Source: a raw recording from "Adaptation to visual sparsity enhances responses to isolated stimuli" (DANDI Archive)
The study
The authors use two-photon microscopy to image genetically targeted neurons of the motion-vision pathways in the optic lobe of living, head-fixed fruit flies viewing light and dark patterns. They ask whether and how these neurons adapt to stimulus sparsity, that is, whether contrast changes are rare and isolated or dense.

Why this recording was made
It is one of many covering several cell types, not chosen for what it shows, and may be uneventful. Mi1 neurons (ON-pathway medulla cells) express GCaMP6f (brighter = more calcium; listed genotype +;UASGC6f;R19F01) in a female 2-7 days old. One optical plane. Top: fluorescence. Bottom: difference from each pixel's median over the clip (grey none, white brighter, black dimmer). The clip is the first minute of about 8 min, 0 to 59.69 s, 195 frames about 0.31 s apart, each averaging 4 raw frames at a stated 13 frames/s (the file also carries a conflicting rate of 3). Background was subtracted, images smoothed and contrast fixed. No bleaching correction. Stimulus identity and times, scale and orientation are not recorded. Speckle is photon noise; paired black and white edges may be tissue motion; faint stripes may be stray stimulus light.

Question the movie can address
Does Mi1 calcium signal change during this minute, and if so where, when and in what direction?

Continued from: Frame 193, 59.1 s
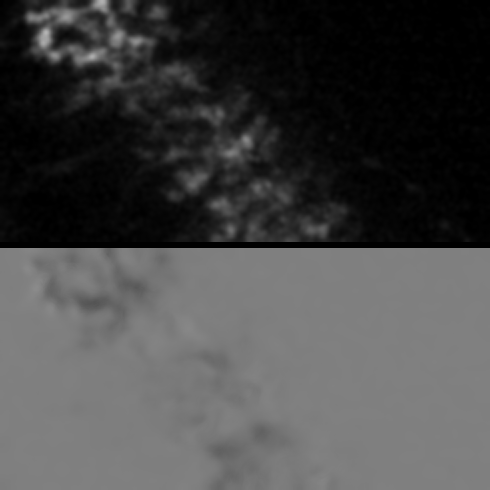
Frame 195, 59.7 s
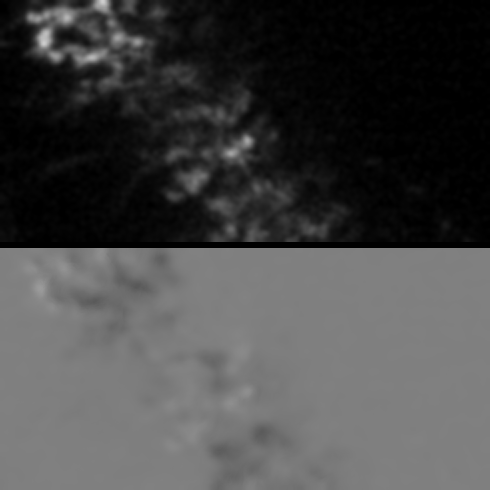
Mi1 arbors end the minute between array-wide responses, with calcium near or moderately below the median. The far-end clumps that were low at 59.1 s stay about a third low, so their columns probably still lack a light increment that would lift L1's inhibition. A few mid-array clumps edge toward or just above their median by 59.7 s, but the gain is small and the arbors look slightly crisper, so local drive and focus cannot be separated. The ring now shows a bright outer edge paired with dark inner ones, so displacement probably contributes and its low at 59.1 s is weaker evidence for a calcium dip than I suggested.

Over the minute, then, Mi1 calcium does change. Brief array-wide rises at 0.3 and 4.0 s come first; from 7.1 s, nine more come about 6 s apart, mostly fading within a few seconds, with ring-first and far-end-first onsets alternating throughout. That fits a roughly 12 s stimulus cycle, and another fly's Mi1 recording from the same study shows nearly the same timing, which points to a shared stimulus programme. Its identity, and whether sparsity adapts these cells, cannot be settled without stimulus times.

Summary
Mi1 neurons repeat once per medulla column, so neighbouring arbors view neighbouring points in space. From other work, light hyperpolarizes L1, which lifts its glutamatergic inhibition; Mi1 then depolarizes, calcium enters and T4 is excited. GABAergic pathways also contribute to this ON response (PMC6845231). Here Mi1 calcium starts uneven, rises briefly along the array at 0.3 s, holds a patchy plateau and rises everywhere again at 4.0 s. Nine broad rises follow, peaking near 7.1, 12.9, 19.4, 24.9, 31.4, 37.2, 43.7, 49.2 and 55.7 s. Most lose the bulk of their excess within about 1 s, though local tails last longer. The ring end leads at 6.8, 19.1, 31.1, 43.4 and 55.4 s; the far end leads at 12.6, 24.6, 36.6 and 48.6 s. Between rises, neighbouring groups brighten and dim separately. A visual stimulus of about 12 s period is the likely cause: another fly's Mi1 recording from the same study shows nearly the same rise times and also alternates its order. No stimulus record confirms it. The minute ends between responses. All times assume the stated 13 frames/s.

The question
Yes: Mi1 calcium changes repeatedly, in both directions, across the whole visible array but with different timing at its two ends. The movie answers where, when and in what direction clearly for the large rises and partly for small changes. The clearest evidence is the ring-led pair at 31.1 and 31.4 s, repeated at 55.4 and 55.7 s, and the far-end-led pairs at 24.6 and 24.9 s and 36.6 and 36.9 s. Arbors brighten in place, so displacement cannot explain most of the gain, and repeated reversals exclude bleaching as the main cause. Ring changes before about 3.4 s and at 59.7 s are unreliable because the plane or tissue moved. Adaptation cannot be judged: later peaks are only about 10% lower, and the level between rises is about a quarter lower after 40 s, but bleaching and focus could do both.

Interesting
1. Mi1 response order alternates between the two ends in all nine rises, which come alternately about 5.5 to 5.8 and 6.5 s apart. Onset crosses the array in roughly 0.2 to 0.5 s, close to the frame time. Edges or bars crossing in opposite directions could produce this. I am confident of the alternation, less so of the cause. Stimulus timestamps, mapped receptive fields and faster imaging would test it.

2. Mi1 arbors often lie below their median between rises, but a dip just before leading a rise is not a rule. The outermost far end falls before 24.6 and 36.6 s, yet is above its median before 12.6 s and steadily low before 48.6 s; the ring shows no clear fall before its rises from 19.1 s on. Darkening could suppress tonic calcium, but a median that includes responses may lie above rest. Grey-screen baselines and isolated light decrements would help. Removing GluClα from Mi1 alone would be a weak test, because Mi1 responses survive it (PMC6845231).

3. Decay differs by place: after 31.4 s the ring declines slowly while a mid-array group dips below its median. This could reflect local contrast or cell-specific clearance; I favour contrast, with low confidence, because the ring decayed faster after 19.4 and 43.7 s. Full-field flashes with motion correction would separate them: differences that persist would point to the cells.

